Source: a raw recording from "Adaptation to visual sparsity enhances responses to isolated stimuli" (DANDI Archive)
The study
The authors use two-photon microscopy to image genetically targeted neurons in the optic lobe of living, head-fixed flies viewing light and dark patterns. They ask how ON (brightening) and OFF (darkening) pathway neurons adapt to stimulus sparsity, that is, whether contrast changes are rare and isolated or dense. The optic lobe is built of repeating columns; neighbouring columns serve neighbouring points of the visual field.

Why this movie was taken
It is one of many recordings of different cell types, not chosen for what it shows. Mi1 neurons (ON-pathway medulla cells) of a 2-7-day-old female express GCaMP6f (R19F01 driver; brighter = more calcium). One plane. Top: fluorescence. Bottom: change from each pixel's median in this clip (grey none, white brighter, black dimmer). One minute, starting 1.5 min into an 8 min recording; 195 frames, each averaging 4 raw frames, about 0.31 s apart at the stated 13 frames/s (the file also carries a conflicting rate of 3). Background subtracted, smoothed, fixed contrast. Stimulus type and times, and scale, are not recorded. Speckle is photon noise; paired black and white edges may be tissue motion; faint stripes may be stray stimulus light. Motion and bleaching were not corrected for this clip beyond the authors' alignment. The picture may be rotated or mirrored.

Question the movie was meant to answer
Does calcium in Mi1 neurons change during visual stimulation, and where, when and in which direction?

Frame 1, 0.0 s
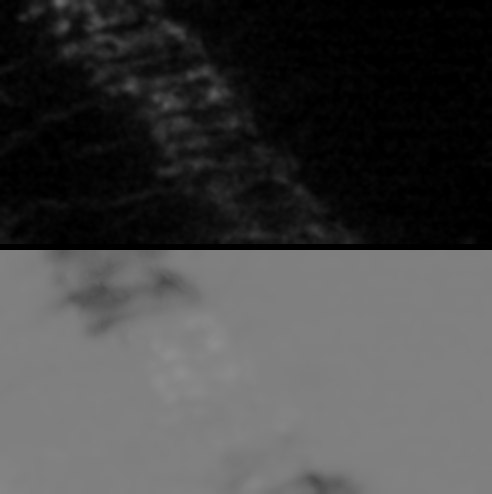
Mi1 neurons repeat once per column across the medulla. From other work, each receives glutamate from the lamina neuron L1, which quiets when its point in space brightens. ON responses in Mi1 need chloride channels: they vanish when the glutamate-gated channel GluClα is lost throughout the brain, yet survive its removal from single cell types, and GABA acting through Rdl also contributes (PMC6845231). Brightening therefore probably frees Mi1 from inhibition arriving by more than one route; calcium enters, and its putatively cholinergic synapses excite the motion-detecting T4 cells (PMC5435463). Mi1 arbors occupy layers M1, M5 and M9/10, joined by a thin neurite along the column. The experiment asks how this ON signal adapts when contrast changes are rare or dense.

Here the Mi1 population forms an oblique band crossed by rung-like neurites, with brighter knots along its two margins that are probably arbors in two medulla layers; which layers cannot be told. Faint fibres leaving one side may be neurites continuing to another layer or to cell bodies.

Calcium is already uneven among columns. GCaMP6f sits below its clip median in a group of columns toward one end of the band, across both margins, and in a smaller group at the opposite end, while the columns between are slightly above theirs. Spanning both layers by column suggests local visual input rather than a whole-tissue shift, though one frame cannot show whether these columns are inhibited or simply not yet excited.

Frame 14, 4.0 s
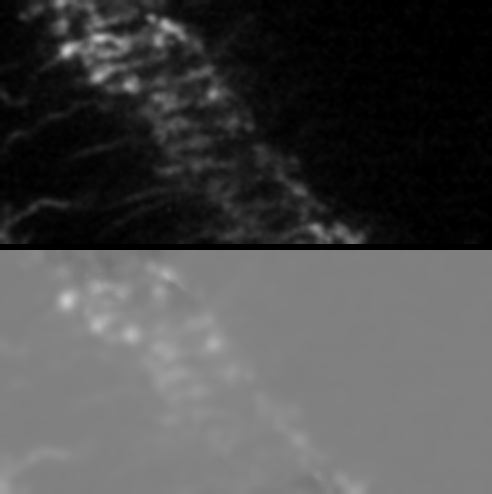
The Mi1 columns that began low have now been excited together. For most of the interval their GCaMP6f stayed below median, apart from a partial, brief recovery at about 1.2 s. Then, between 3.4 and 4.0 s, calcium more than doubled in the end group, rising above median in arbors along both margins, and in the smaller group at the opposite end, which reached about its median. Columns between them started higher and rose over the same frames, by about half. A fast ON response would look like this: light probably brightened at these columns' points in space, L1 glutamate fell, and Mi1 depolarised. Because both distant groups rose at 1.2 and 4.0 s, a broad stimulus is likelier than a small spot, though its timing is unknown.

Single arbor knots along one margin brightened earlier, one by 1.2 s and a neighbour by 2.8 s, so columns can also be driven individually. The outlying fibres brightened from about 1.2 s while the end columns were mostly still low; this may be calcium in those neurites, or a slight focus shift.

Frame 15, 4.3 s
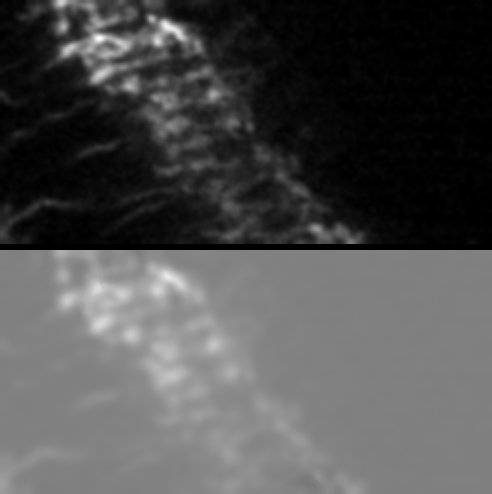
The Mi1 response is still building across the whole band. GCaMP6f rises further in the end group, along both margins and in the rungs between them, and the middle columns climb from about twice to three times their median. Both layers strengthen together, as expected if depolarisation spreads through each whole Mi1 cell. At 4.0 s the middle columns had already covered about as large a share of their rise as the far margin of the end group, so the band is rising nearly in step. This favours one broad release from L1 inhibition, with calcium still accumulating, though a stagger shorter than the 0.3 s between frames would be missed.

Columns do not share one time course exactly. The margin knot that was brightest at 4.0 s barely changes while its neighbours gain about half again, and the outermost cells at the opposite end rise only slightly. Different stimulus histories could explain this.

One outlying fibre also brightens and sharpens, so calcium may be rising in that neurite, but a slight focus shift could contribute there and to the knot's changed shape.

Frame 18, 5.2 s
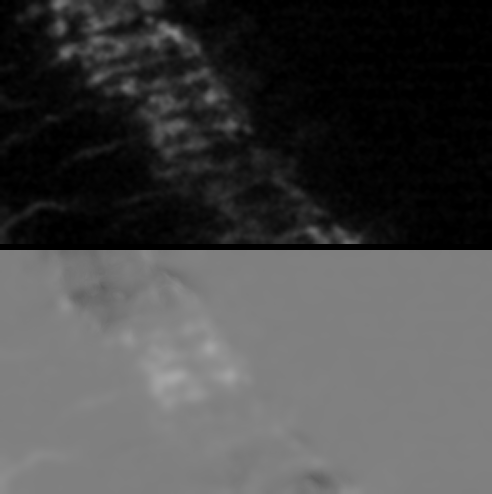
The Mi1 response is ending, and it ends column by column. In the end group GCaMP6f falls steeply from 4.3 s, in both layers and the rungs between, and by 5.2 s much of that group is again slightly below median. The middle columns hold their signal through 4.6 s and are still nearly twice their median at 5.2 s. The margin away from the fibres, toward the opposite end, brightens a little at 4.6 s, then also fades.

From other work, GCaMP6f itself takes a few tenths of a second to decay, so the end group's calcium entry probably stopped soon after 4.3 s. Either its brightening was brief and L1 glutamate returned, or Mi1's response was transient under steady light. Falling below median looks like a return to the low starting state, not proof of added inhibition.

The middle columns rose almost in step with the end group but fall later, and toward a higher level. Longer or steadier light at their points in space would do this, as would slower calcium clearance there. The outlying fibres dim too, suggesting that calcium contributed to their brightening.

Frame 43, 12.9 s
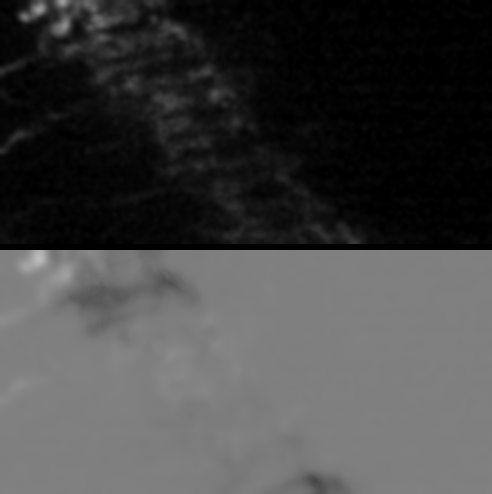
The Mi1 columns respond again across the band, after a spell in which their resting levels differed. From 5.5 to 9.2 s the middle columns never return to median: GCaMP6f stays about 1.4-1.9 times median there in both layers, while the end group and the outermost opposite-end cells sit near half of theirs or lower. Steady light on the middle columns would hold them this way, keeping L1 quiet.

At 9.5 s calcium rises at both ends, and at 9.8 s columns at the opposite end peak, the outermost only briefly reaching about median. The middle columns peak at 9.8-10.2 s, and the end group with its extreme-end cells at 10.2 s, across layers and rungs. By 11.7 s the end group is low again and the middle fades toward median. A brightening that moves toward the end group, or a broad one whose response peaks slightly later there, would fit. The ends' response lasts only about a second, as at 4 s.

A few arbor-like knots at the extreme fibre-side end stay bright at 11.7 and 12.9 s beside dim columns, and fibres nearby brighten too. The tissue is nearly in place then, so sustained calcium in a few cells, perhaps from local light, is likelier than a focus change.

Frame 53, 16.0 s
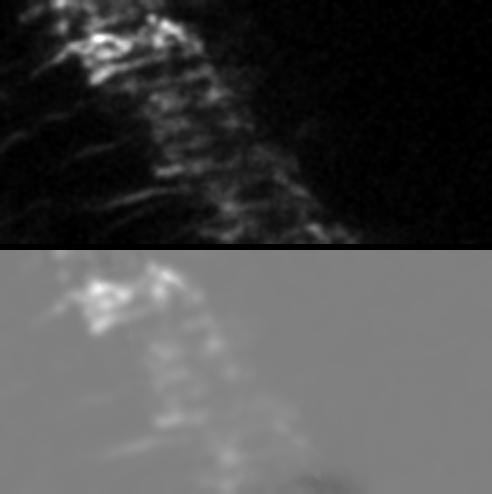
The Mi1 population is responding as a sequence of columns, with the calcium rise reaching the end group after the columns toward the opposite end. At 13.5 s only a few middle columns near the end group were slightly above median. Between 14.8 and 15.1 s GCaMP6f jumps in the middle columns and many columns toward the opposite end, across both layers, while the end group is still low. The end group crosses its median around 15.4 s and is strongly bright in both layers by 16.0 s, when the columns toward the opposite end are already fading. A brightening that moves across the eye, or patches lit in turn, could release neighbouring columns from L1 inhibition in this order.

The extreme-end knots, bright since about 10 s, fade as the adjacent end group rises, so neighbouring columns are probably seeing different light. The outermost opposite-end cells stay below median, though less so.

Fibres brighten along with the columns they approach, first beside the middle and later beside the end group. With the tissue hardly moving, that local matching strengthens the case for calcium in Mi1 neurites over a focus shift.

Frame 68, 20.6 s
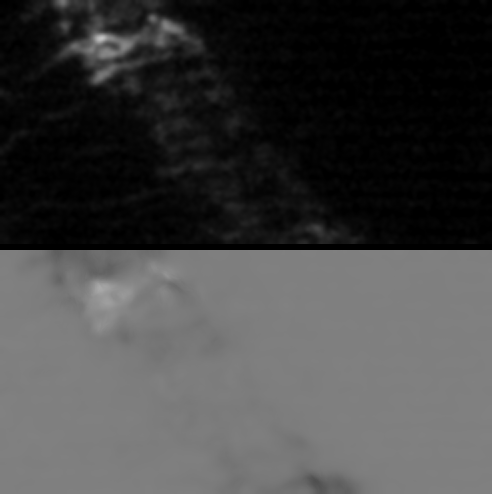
The end group of Mi1 cells is held in a high-calcium state for about 4 s, then the whole population falls together. GCaMP6f there is near three times median at 16.9 s, and instead of holding steady it ripples: it dips at 17.2-17.5 s, recovers at 17.8 s and is strong again at 19.7-20.0 s, in both layers. The response at 4 s faded within about a second, so repeated brightenings, each lowering L1 glutamate, probably renew this one. The ripple favours that over steady light.

Other columns keep their own time courses. The middle columns peak at 16.9 s, rise again at 17.8 s and then fade, while the outermost opposite-end cells, long below median, first rise above it at 17.2 s and hover around it, mostly above, until about 20 s.

Between 20.0 and 20.6 s calcium drops in every column. By 20.6 s the end group is only slightly above median, the middle is at about two thirds of its median, the opposite end is clearly low and the fibres dim. Widespread darkening restoring L1 inhibition would explain this. Faint stripes of stray light appear too, but they are far weaker than the drop.

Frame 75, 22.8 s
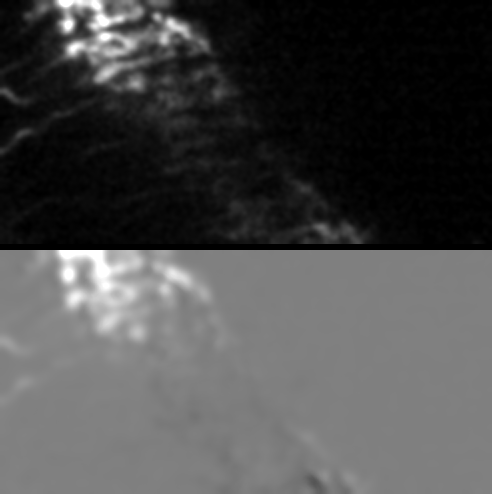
After a low spell of more than a second, the Mi1 end group is excited again while the middle columns stay quiet. From 20.9 to 22.2 s calcium is low in the middle and opposite-end columns, and the end group lies near its median. Between 22.2 and 22.8 s GCaMP6f roughly doubles across the end group, in both margins and the rungs between, and in the extreme-end cells as well. Probably light brightened at these columns' points in space, relieving L1 inhibition.

The fibre-side knots at the extreme end, and the fibres beside them, look bright from 21.5 s, before the end group. They appear just as the tissue slides sideways, furthest at 21.5 s, so these structures may only be entering the focal plane. Their early lead is therefore not secure evidence that those cells fired first. Their further rise with the end group at 22.5-22.8 s, while the tissue is moving back, is better evidence of calcium.

Knots and end group are high together here, so their opposite changes at 16.0 s do not imply mutual suppression. Opposite-end columns rise a little at 22.2 s, just ahead of the end group, but paired edges there make that change uncertain.

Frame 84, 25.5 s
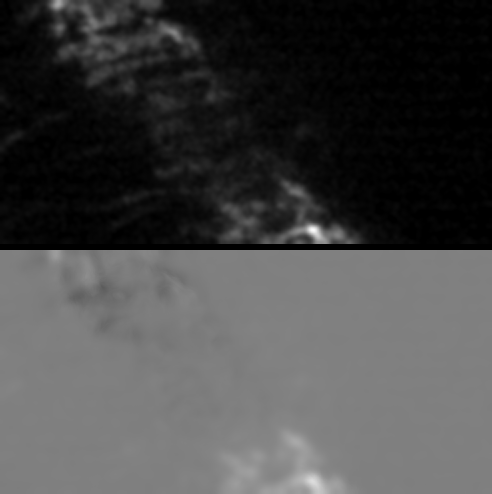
The Mi1 cells now pulse about once a second, with the two ends alternating. The opposite end peaks at 23.4, 24.3 and 25.5 s, in both layers. The end group is low or falling at 23.4 and 24.3 s and peaks one or two frames later, at 23.7 and 24.9 s, across both margins and the rungs; by 25.5 s it is again below median. Each pulse rises and falls within a few tenths of a second, so calcium is being driven and cleared quickly. A bright pattern crossing the columns' points in space repeatedly, or patches lit in turn, would relieve L1 inhibition this way.

The middle columns join weakly, near 23.7 s and more clearly at 24.6 s, when their neighbouring fibres also brighten. The opposite end leads the end group by about 0.3 s, which suggests inward travel, but in so regular a cycle the reverse, with a longer lag, would look similar at this frame rate.

The ends overlap at 23.7 s, so strict mutual suppression is unlikely. Tissue movement does not explain the alternation, which remains when the displacement is allowed for. The peak in the end group weakens slightly over these cycles, while the opposite end holds its size.

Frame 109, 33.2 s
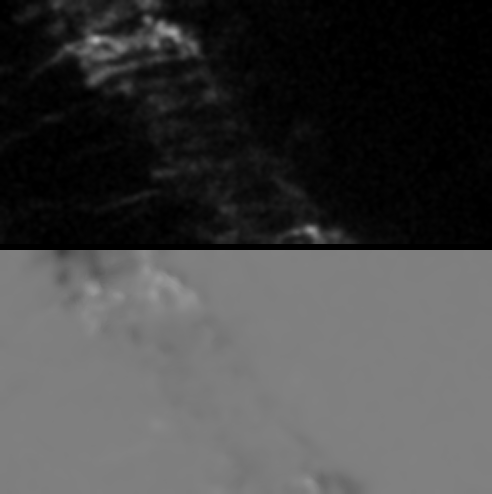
The alternation between the two ends of the Mi1 band continues for two more cycles, then gives way to slower, separate responses. The end group peaks at 25.8 and 26.8 s, and the opposite end at 26.5 s, about as strongly as at 25.5 s. By 27.7 s the end group and middle have fallen to about half their median and stay there until 29.2 s, while the opposite end remains slightly above its own. Darkening or a pause in the pattern would let L1 inhibition return in the low columns.

The end group is next excited at 29.5-29.8 s, in both layers and the rungs, as strongly as at 26.8 s. Its GCaMP6f then declines over about 2 s to below median at 32.0 s, and a second rise peaks at 32.6 s. The unchanged size at 29.8 s gives no sign of adaptation after repeated pulses. The extreme-end cells join briefly at 29.8 s but not at 32.6 s, so the later brightening probably covered fewer columns' points in space.

Opposite-end calcium also rises slightly at 29.8 s and then falls below median by about 30.5-30.8 s. Middle columns stay mostly below median. A fibre joining the end group remains visible when that group dims at 32.0 s.

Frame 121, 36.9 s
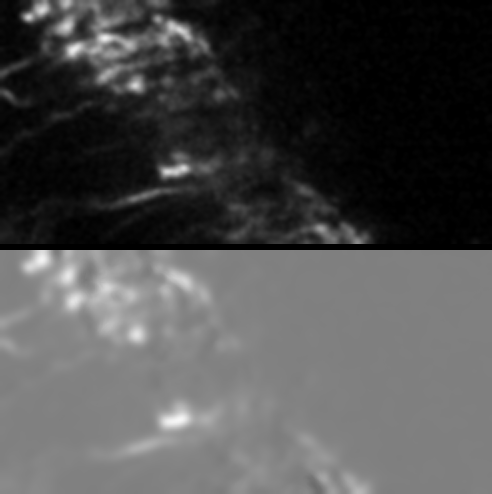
A few Mi1 structures enter a prolonged high-calcium state while most neighbouring columns stay low. From 33.5 s GCaMP6f jumps in one middle arbor on the fibre-side margin and in a fibre entering the band beside it. Both peak at 34.5-34.8 s, at more than six times their medians, and remain above four times at 36.9 s. They brighten while the tissue is still in place and stay dim when it slides the same way at 21.5 s, so calcium entry is far likelier than a focus change. Their shared onset and decline suggest one cell, although no join is visible. A weaker signal reaches into the rung beyond the arbor, as expected if the whole cell is depolarised.

The extreme-end knots and fibres near them brighten from about 34.5 s as the tissue slides sideways, furthest at 35.7 s. The same structures brightened with the slide at 21.5 s, so they are probably entering the focal plane.

The end group rises weakly at 34.5-34.8 s, falls below median by 36.0 s, then rises strongly at 36.9 s with the opposite end. That late rise fits a broad brightening relieving L1 inhibition. The middle arbor's lone signal, unmatched by its neighbours, may reflect lasting local light or calcium activity intrinsic to that cell.

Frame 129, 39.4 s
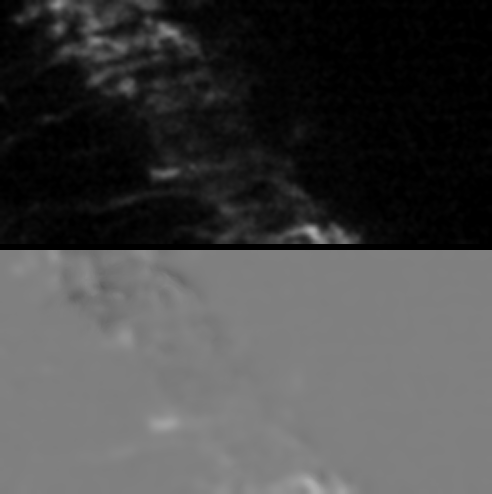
The Mi1 population goes through a second full cycle of excitation, while the middle arbor's prolonged calcium runs down. GCaMP6f in the end group falls from 36.9 s to about median at 37.5-37.8 s, doubles by 38.2 s, peaks near 38.5 s in both layers and the rungs, then returns to just below median by 39.4 s. Light probably brightened there again, relieving L1 inhibition. This peak, about 1.6 s after that at 36.9 s, is at least as strong, so there is no sign of steady, lasting adaptation.

The opposite end follows the end group each time. It peaks at 37.2 s, one frame after the end group, and at about 38.8 s, then falls to only slightly above median by 39.4 s. The drive therefore seems to reach the end group first, though a lag of one frame is small. Middle columns rise weakly with each cycle.

The middle arbor takes part only a little, gaining about a tenth at 38.8 s on its slow decline. Its neighbouring fibre revives in the same frame, rather more strongly, which keeps alive the case that both belong to one cell.

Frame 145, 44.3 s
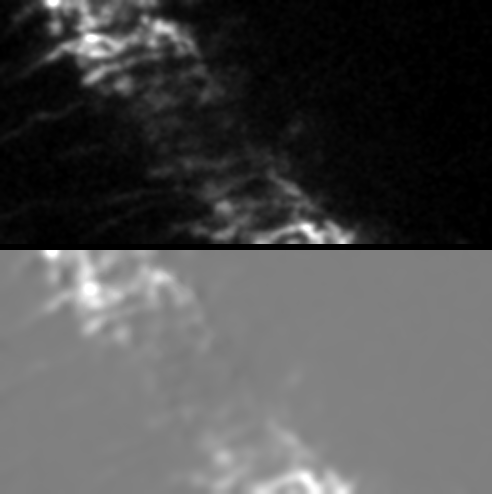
The Mi1 population gives two weak cycles, goes quiet for about 2 s, and then responds strongly in sequence from the opposite end. Calcium in the end group peaks at about 1.2 times median at 40.0 s and about 1.6 times at 41.2 s, with the opposite end rising too. It then sinks below median in both layers from 42.2 s, while the outermost opposite-end cells remain bright throughout.

At 43.4 s GCaMP6f begins to rise in adjacent columns nearer the middle, and at 43.7 s it has jumped there to three or four times median, with the end group still low. At 44.0 s the middle columns rise, doubling in both layers, and at 44.3 s the end group is twice its median in both layers, the rungs and a joining fibre. A brightening crossing these points in space, or patches lit in turn, would relieve L1 inhibition in this order.

The strong response follows only about 2 s of quiet. Recovery from adaptation could enlarge it, but so could a larger brightening.

The middle arbor's calcium, raised since 33.5 s, has decayed by about 41.8 s. Arbor and fibre then both brighten again briefly at 44.0 s with the middle columns, which is consistent with one cell responding to the same input as its neighbours.

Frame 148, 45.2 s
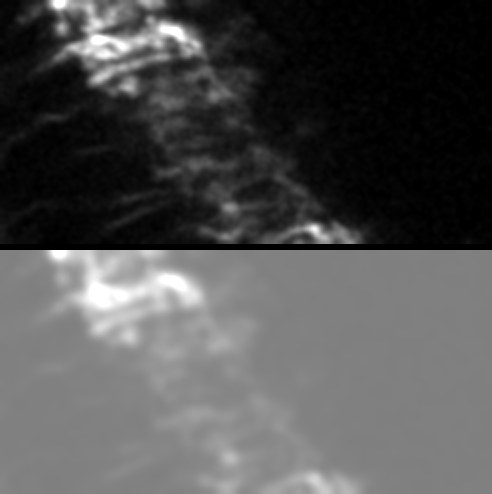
The Mi1 response again passes from the opposite end through the middle columns to the end group. At 44.6 s, GCaMP6f peaks in columns between the opposite end and the middle, across both layers and the rungs, while the end group drops close to its median. At 44.9 s those columns begin to fade, the middle columns rise to about twice their median in both layers, and the end group recovers, reaching by 45.2 s about three times median, stronger than at 44.3 s. A brightening moving across these columns' points in space, or patches lit in turn, would relieve L1 inhibition in this order.

The end group's dip within one frame is fast, but it remains after allowing for tissue displacement, and it falls where a gap between two pulses would. Its rebound is a second excitation about 0.9 s after the first, as at the opposite end, with no sign yet of strong adaptation.

Fibres beside the opposite-end columns brighten with them or one frame later and then fade, consistent with calcium in their neurites.

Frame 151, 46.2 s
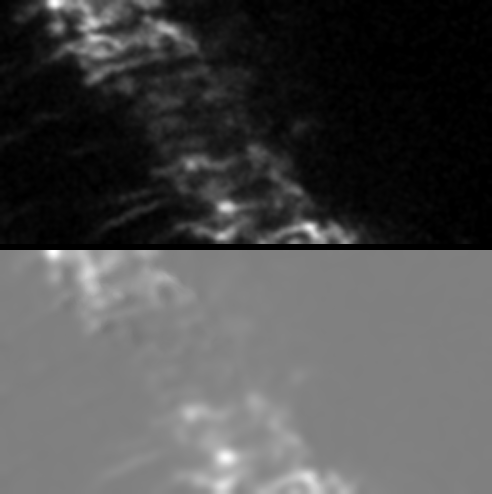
The opposite-end Mi1 columns are being excited again as the end group's response runs down. GCaMP6f in the end group falls smoothly from 45.2 s in both layers and the rungs. The extreme-end knots peak one frame later, at 45.5 s, so the excitation continues outward along the band. By 46.2 s the columns facing the middle are at about median and the rest of the end group remains above it. This decline over nearly a second is what GCaMP6f decay would give if calcium entry stopped soon after 45.2 s.

Middle columns are nearly back to median by 45.8 s, when the outermost opposite-end arbors strengthen. By 46.2 s columns nearer the middle have risen in both layers, with one fibre-side knot and the adjoining fibres, although slight tissue movement may sharpen these.

The new rise again starts at the opposite end and spreads inward, about 1.5 s after the 44.6 s peak. Another brightening travelling the same way, relieving L1 inhibition column by column, is probable. Its prompt return shows no long refractory period there.

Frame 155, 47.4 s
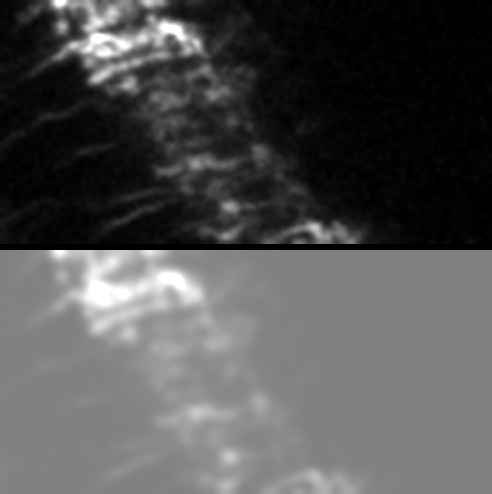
The Mi1 response passes inward from the opposite end twice in quick succession, the second time ending in a strong burst of calcium in the end group. The rise seen at the opposite end at 46.2 s is followed at 46.5 s by smaller rises in the middle columns and along both margins of the end group. The opposite end then brightens again at 46.8 s. At 47.1 s GCaMP6f peaks in columns facing the middle, along a rung and in the fibres beside it, and the middle columns rise to more than twice median. At 47.4 s the opposite end is fading, most clearly along the margin away from the fibres, the middle stays raised, and the end group jumps to about three times median in both layers, the rungs and a joining fibre.

With the sequences that ended at 44.3 and 45.2 s, this makes four passes in about 4 s, reaching the end group about 0.9-1.3 s apart. That supports a brightening that crosses these columns' points in space repeatedly, relieving L1 inhibition in turn. Patches lit in the same order would look alike.

The step from opposite end to middle, and from middle to end group, takes about 0.3 s each, close to the frame interval, so the speed is only roughly known.

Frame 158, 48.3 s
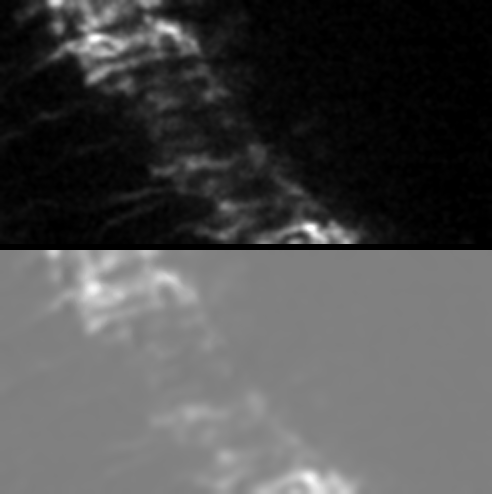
The Mi1 end group's burst ends by progressing outward, while the opposite-end columns are excited again. At 47.7 s, calcium is fading in the middle columns and the part of the end group beside them, yet GCaMP6f is still rising in the extreme-end knots. By 48.0 s the end group has fallen steeply in both layers, with those knots fading last. This continues the order of 47.1-47.4 s, as expected if a brightening moves on across the columns' points in space.

At 48.0 s the columns facing the middle rise again across a rung and knots at both margins, more weakly than before, then ease by 48.3 s as the outermost opposite-end arbors strengthen. This comes about 0.9-1.2 s after the previous pulse there, within the 0.6-1.5 s spacing of the pulses since 43.7 s, so the drive is repeated but not evenly timed at this frame rate.

The middle columns stay only slightly above median. The end group's partial rebound at 48.3 s follows the opposite-end rise by one frame, as in the earlier passes, so new calcium entry is probable.

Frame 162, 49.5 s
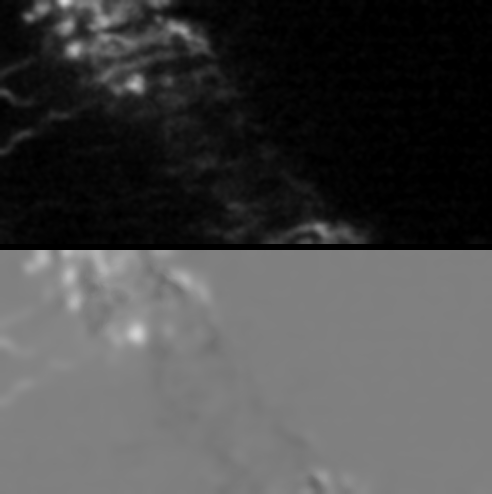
The Mi1 end group completes another excitation, then calcium falls in columns throughout the band. GCaMP6f rises further from 48.3 to 48.6 s across both layers and the rungs, again following a rise at the opposite end. Opposite-end columns fade first, most steeply by 48.9 s, and the end group declines until much of it is near median at 49.5 s. Light driving these columns probably ended in that order, restoring L1 inhibition.

A fibre-side knot between the end group and the middle instead brightens from 48.9 s, and it stays bright with the extreme-end knots and outlying fibres. Sustained local calcium could do this, but the whole band is sliding sideways, leaving paired edges, so these structures may be entering the focal plane. Extreme-end knots and fibres brightened with similar slides around 21-22 and 34-37 s, which favours focus. The middle arbor that was bright at 34-39 s stays dim now, so a slide alone does not light it.

The middle columns' drop below median remains after the displacement is allowed for, so it probably reflects less calcium.

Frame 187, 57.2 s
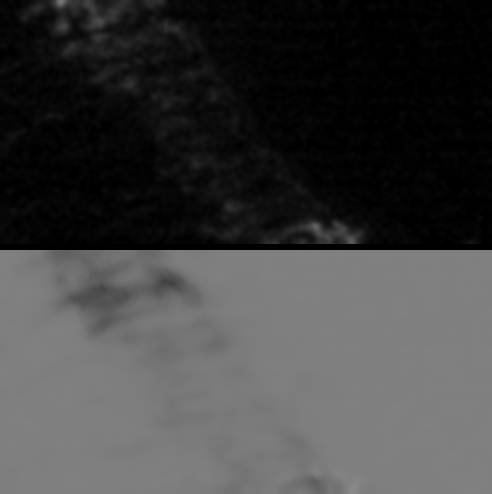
The Mi1 cells at both ends of the band hold raised calcium for several seconds, then columns throughout the band fall to a low state. GCaMP6f in the end group rises at 50.8 s, dips to about median at 51.4 s, and is raised from 52.0 to 55.7 s, in both layers. It fluctuates, with peaks near 53.2, 54.8 and 55.4 s and a dip close to median at 53.8 s. The opposite end stays high from 51.7 s with smaller ripples. Repeated brightenings relieving L1 inhibition probably sustain this, since steady light would not by itself produce the dips. Middle columns beside the end group are below median meanwhile, so the drive is local.

The extreme-end cells are already low at 56.0 s, while the end group nears median and the opposite end fades last. By 57.2 s the end group is near a third of its median in the same arbors and rungs that were bright, so lost calcium is likelier than lost focus. Broad darkening restoring L1 glutamate is a probable cause.

The fibre-side knot and outlying fibres fade by 52.0 s as the paired edges disappear, strengthening the focus-shift explanation for them.

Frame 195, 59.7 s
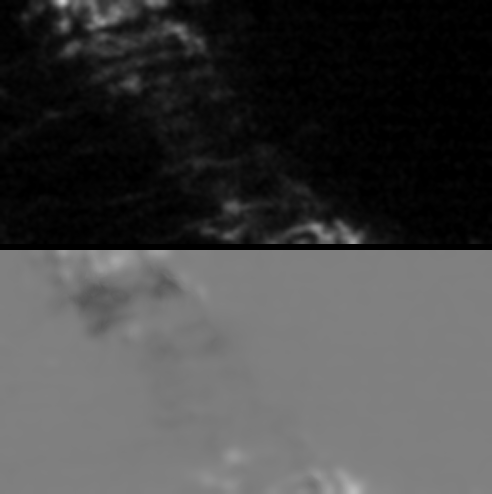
The Mi1 cells leave the low state unevenly, at the two ends of the band. The extreme-end cells rise first, from 57.5 s to slightly above median at 57.8-58.2 s, with a weak lift elsewhere in the band, and all of this is gone by 58.5 s. The tissue shifts slightly at that moment and nearby fibres sharpen, so focus may contribute. A firmer recovery follows at the opposite end, where GCaMP6f is above median from 58.8 s in the outermost cells, and in fibre-side knots and columns facing the middle by 59.1-59.4 s. The extreme-end cells rise again at 59.7 s. Light probably brightened at these regions' points in space separately, relieving L1 inhibition.

The columns of the end group facing the middle stay well below median in both layers, so the recovery is not an image-wide change. The middle stays at about half its median.

The order of the ends has differed between episodes: inward from the opposite end at 44-48 s, but end group slightly first at 37-39 s. With no fixed order, changing light input is a likelier cause than built-in delays, although without stimulus times neither that nor adaptation can be tested.

